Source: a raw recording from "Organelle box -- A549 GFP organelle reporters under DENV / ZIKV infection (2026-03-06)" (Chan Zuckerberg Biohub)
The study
Live human lung adenocarcinoma cells (A549), each well carrying one GFP-tagged organelle marker, were imaged in 3D every 6 h on a spinning-disk confocal, with Dengue virus, with Zika virus, or uninfected (two wells).

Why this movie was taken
It is one of nine fields of the Zika well (D3) for VPS35, collected for comparison with Dengue (C3) and uninfected (A3, B3) wells; it was not chosen for what it shows. Left panel: GFP-tagged VPS35, a marker for retromer / endosomes, as a maximum projection that may not span the cells' whole depth, shown with gamma 0.7 and fixed contrast; the brightest parts can saturate. Right panel: label-free phase of the same field, one plane, reconstructed from brightfield. No channel reports which cells are infected. There are only 4 frames, at 0, 6, 12 and 18 h after the first; filming began a few hours after virus was added, dose not given. Scale 0.353 µm per pixel. Cells can move, divide or detach unseen between frames. Bleaching, drift and focus were not corrected. Fields of one well may overlap and are not independent replicates.

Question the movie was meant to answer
Do the VPS35 signal and the cells' appearance in phase change over 18 h in a Zika-virus-treated well, and if so how, compared with the other conditions?

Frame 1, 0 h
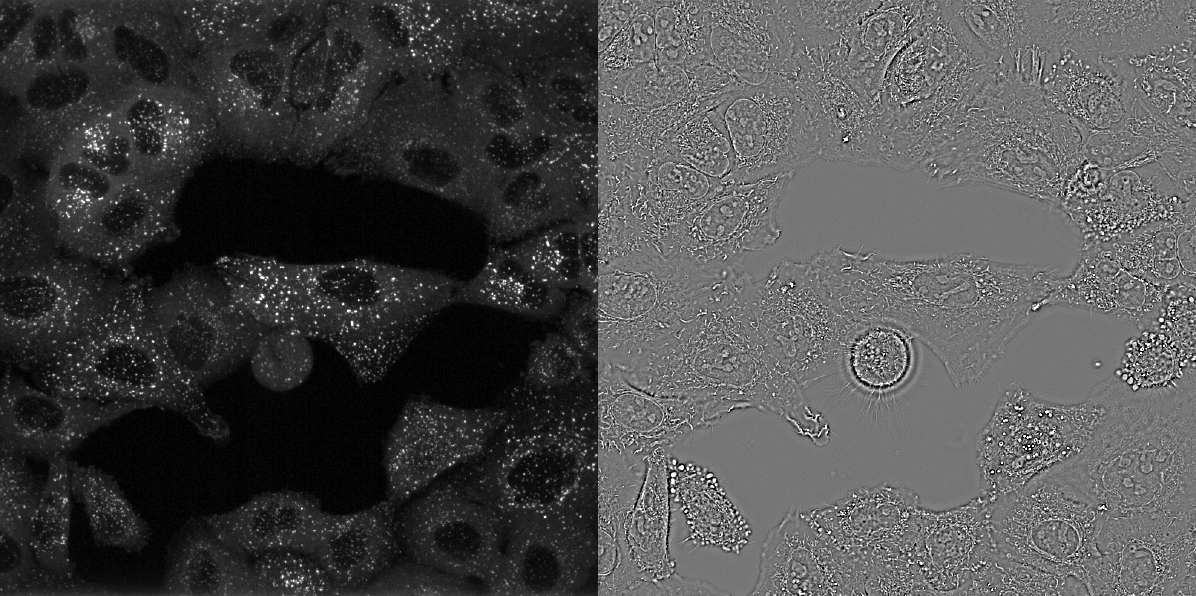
These A549 cells are sorting endocytosed cargo through retromer. VPS35 is the scaffold of its VPS26-VPS35-VPS29 core, which cycles between cytosol and endosomal membrane and helps return receptors to the Golgi or plasma membrane instead of to lysosomes. Both pools show here: a dim cytosolic haze that largely spares the nuclei, and bright puncta that are probably retromer-coated endosomes. Dots over nuclei most likely lie above or below them, superimposed by the projection.

Zika is known to enter by endocytosis, fuse from acidified endosomes and replicate on ER membranes, so the experiment asks whether infection alters this sorting system or cell health. Filming began hours after virus addition, so this is not a pre-infection baseline, and no signal identifies infected cells.

Most cells are spread and attached in an incomplete monolayer, with intact nuclei. Retromer varies between neighbours: the cell bridging the central gaps carries many large puncta, while the one beside it has fewer, fainter ones. A rounded cell with fine fibres radiating from its edge is probably in mitosis, though early detachment is possible. Its VPS35 haze is brighter, as a thicker cell would give in projection, and it keeps many small puncta but few bright ones. A few compact cells are packed with refractile granules or bear rounded bodies at their margins, suggesting stress, vacuoles or blebbing, but not specifically infection.

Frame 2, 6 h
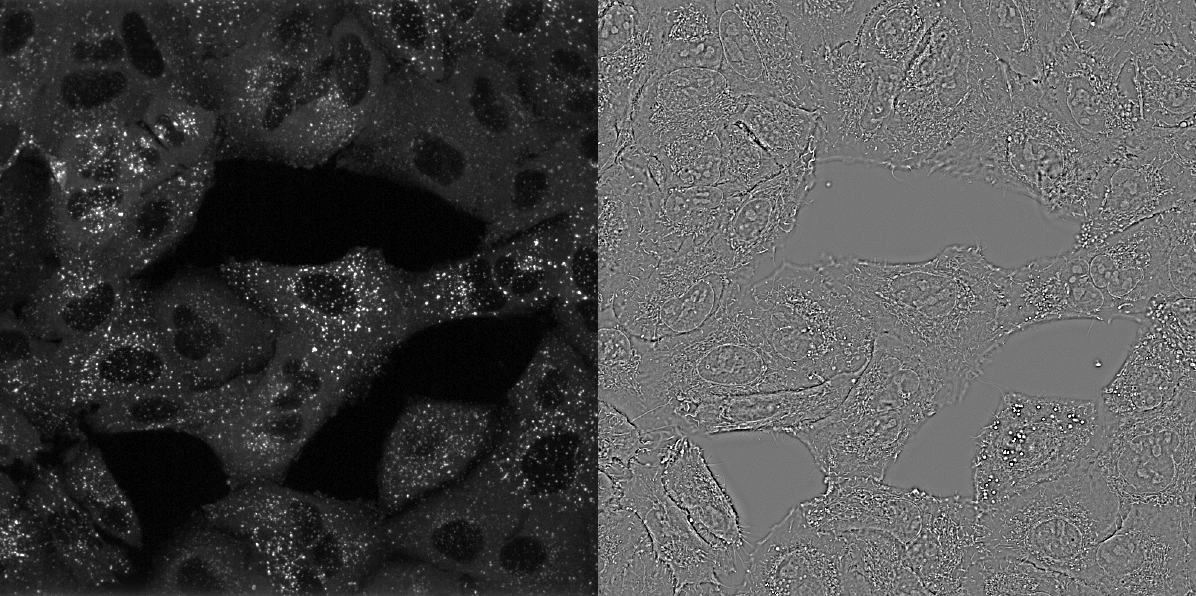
The A549 cells are still growing and spreading, with no sign of collective cell death. The rounded cell at the central gap is gone, and a spread region with two closely spaced nuclear areas, one of them lobed, occupies its place. This favours the mitotic reading over detachment: it probably divided and its daughters flattened, though division itself fell between frames, and a binucleate cell or an incoming neighbour remains possible. A second probable division shows in the upper-left group, where one large nucleus has been replaced by two smaller ones about 11 µm apart, flanking a straight new cell border. In both pairs VPS35 puncta cluster beside the nuclei, in the upper-left pair on the sides away from the border, as expected if endosomes regather near the Golgi and centrosome after mitosis.

Neighbouring cells have also advanced, so bare area falls from about 20% to 14% of the field; the lower gap is now bridged and split, while the upper gap persists. Two compact granular cells, at the lower left and the right edge, look flatter and better attached, suggesting their stress was reversible. Another keeps prominent refractile bodies, about as numerous as before, possibly vacuoles or lipid droplets.

Retromer still shows puncta over cytosolic haze at unchanged density, with the same cell-to-cell variation, so no uniform response attributable to Zika is evident.

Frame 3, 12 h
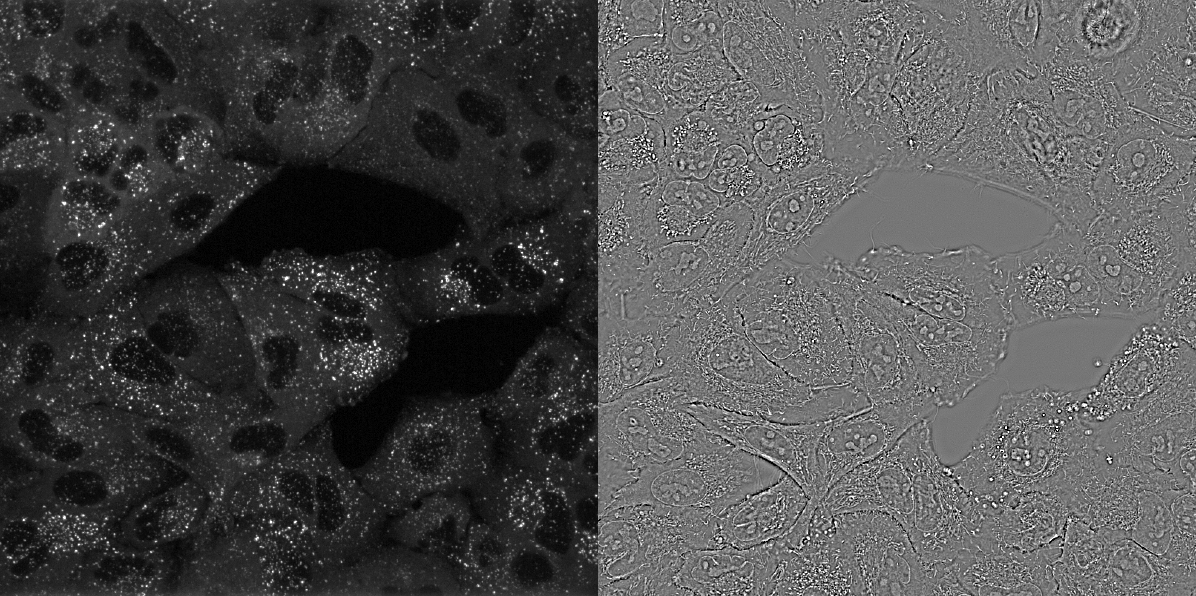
The A549 population keeps dividing and closing its gaps, so any infection here has not visibly stopped the cell cycle or migration. The punctum-rich cell at the central gap had one nucleus; two now lie side by side in its place, with VPS35 puncta massed on their opposite outer sides. It probably divided, handing endosomes to both daughters, which often place their centrosomes and Golgi facing away from each other, though mitosis itself was missed. The two nuclei left by the earlier rounded cell have moved well apart, the lower one in a separately spread cell, which makes the binucleate reading less likely. The upper-left daughters have also moved apart. The lower-left gap is now covered, its last corner only by a thin lamella.

In the upper-left group, coarse granules and VPS35 puncta now crowd beside indented nuclei. In other work Zika-infected A549 cells gather their replication membranes on one side of the nucleus [PMC13288479], but Golgi and endosomes normally collect there too, so this is only a candidate sign.

The cell with refractile bodies has flattened and has fewer of them, again suggesting recovery. The granular cell at the right edge, however, is narrow with a rough margin, so its recovery was not lasting. A rounded body at the upper right, partly in view at 6 h, overlies an interphase nucleus and has no VPS35 disc of its own. It is more likely a cell or debris lying on the monolayer than a new mitosis.

Neighbours still differ in retromer, so no virus-specific change emerges.

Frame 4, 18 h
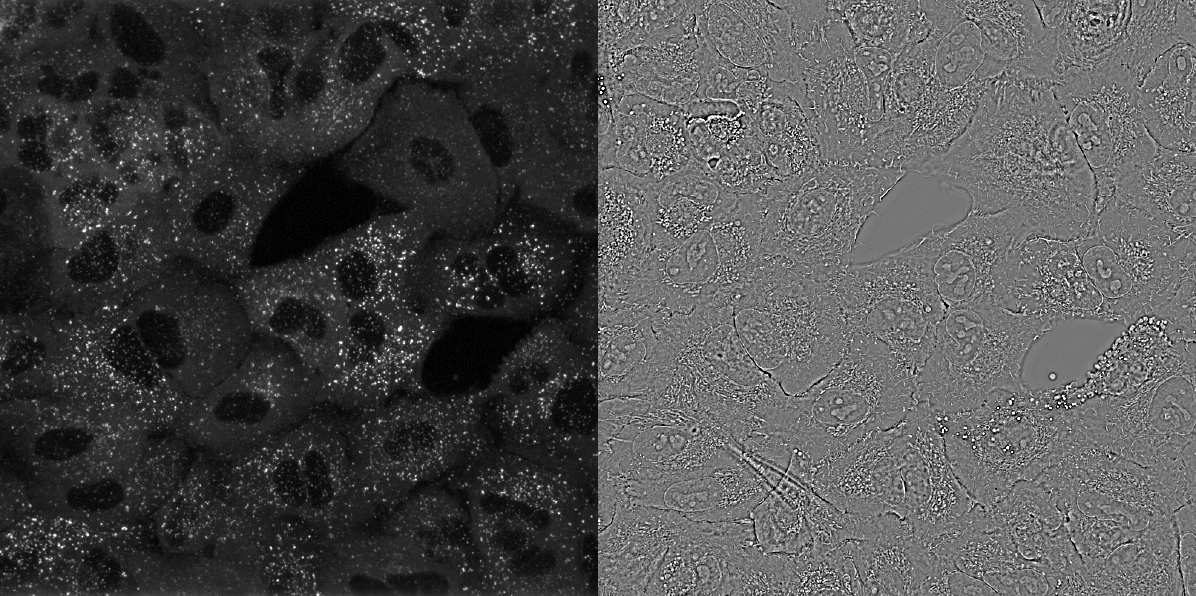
The A549 cells keep closing their monolayer as neighbours spread inward, leaving only about 3% of the field bare. Both central gaps are much smaller, the upper one largely because a broad cell with little VPS35 has spread into it, and the lower-left site is fully covered, with long straight ridges there, probably stretched or overlapping cell edges. The ruffled edge along the upper gap is now smooth, perhaps switching from lamellipodial advance to actin-cable tension.

The two adjacent nuclei at 12 h have separated and rounded, each with abundant VPS35 puncta still mainly on its outer side. This strengthens the reading of division with shared endosome inheritance. The neighbour with few puncta remains poor in them, suggesting that retromer level or reporter expression is a lasting cell trait.

The right-edge cell is now densely granular and narrower but still attached. An upper-left cell has gained a strongly contrasted ridge across its nucleus, probably a fold, raised edge or vacuole rim, and its group stays coarsely granular beside the nuclei; neither is specific to Zika. The rounded upper-right body persists out of focus above the monolayer, with no sign that it flattened or divided. Upper-left puncta average about 15% dimmer than at 6 h while the rest of the field is nearly steady, so general bleaching is unlikely and local focus or crowding may explain it. No field-wide retromer response is evident, and effects smaller than this variation need the control wells.

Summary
These A549 cells sort endocytosed cargo through retromer, whose scaffold VPS35 cycles between a cytosolic pool and endosomal membrane. Both pools, a dim haze and bright puncta that are probably endosomes, persist throughout. At 0 h the monolayer is incomplete and one rounded cell, with brighter haze and mostly small puncta, sits in the central gap. By 6 h a spread region with two nuclear areas occupies its place, and by 12 h these nuclei lie far apart, so it probably divided. In the upper-left group one nucleus becomes two smaller ones across a new border between 0 and 6 h, a second probable division. The punctum-rich cell has one nucleus at 6 h, two at 12 h, and two better separated at 18 h, each with abundant puncta beside it, suggesting that both daughters inherited endosomes. Meanwhile neighbours spread inward: bare area falls from about 20% to 3% of the field, and the lower-left gap is covered by 12 h. A few cells gain or lose refractile granules, some reversibly, without collective rounding or detachment. All three mitoses fell between frames.

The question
This movie answers the question partly. VPS35 keeps its punctate-plus-cytosolic pattern: cytosolic level is flat and puncta stay near 40 per 1000 µm² of cell at every time. One field from each uninfected well, one Dengue field and two more Zika fields also changed little (within about 15%), less than fields differ from one another. Bright puncta fell about 14-22% in the other two Zika fields, rose about 20% in both uninfected fields and held steady here and in Dengue, too few fields to call an effect. Phase changes mainly through gap closure (0 to 18 h) and probable divisions (0 to 6 h and 6 to 12 h). Uninfected cells do the same, their bare area falling from about 30-33% to 10-11%, and they too include rounded cells and granular cells with bodies at their margins. Zika cannot be credited with any of this, or excluded: infected cells are unmarked, and in other work Zika-infected A549 cells begin to round and lose adhesion only around 24 h after infection [PMC9431523], so much of this film may precede visible damage. Subtle changes need puncta measurements across all fields and independent wells.

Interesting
1. Retromer load looks like a lasting cell trait. The punctum-rich cell and its probable daughters hold roughly 45-60 bright puncta per 1000 µm² throughout, their neighbour only 2-6, although its cytosolic haze is just modestly lower. This suggests a difference in endosomes or membrane recruitment more than in total reporter. I am fairly confident of the pattern, not its cause. Tracking lineages with frequent imaging, then staining endogenous VPS35 and EEA1, would test it.

2. The rounded cell at 0 h keeps small puncta at normal density but fewer bright ones. Rounded cells in another Zika field and one uninfected field look similar, so this is probably ordinary mitosis, when early endosomes are known to disperse [PMC4756281], or endosomes outside the projected depth. Confidence is low, from few cells; one rounded cell in the other uninfected well had almost no detectable puncta. Full-depth imaging every few minutes with a DNA dye and a second endosome marker would test it.

3. Granules change in two ways. The lower-left cell flattens by 6 h, whereas the right-edge cell improves, then becomes densely granular; uninfected cells also look like this, so passing stress is likely. Separately, upper-left cells become steadily more granular, with coarse granules and VPS35 puncta crowded beside indented nuclei at 12 and 18 h. Zika-infected A549 cells gather replication membranes on one side of the nucleus [PMC13288479], but some uninfected cells have granular zones there too. Confidence is moderate for the change and low for its cause. Staining viral RNA, ER and Golgi, with lipid-droplet and lysosome dyes, compared with uninfected cells, would distinguish these.

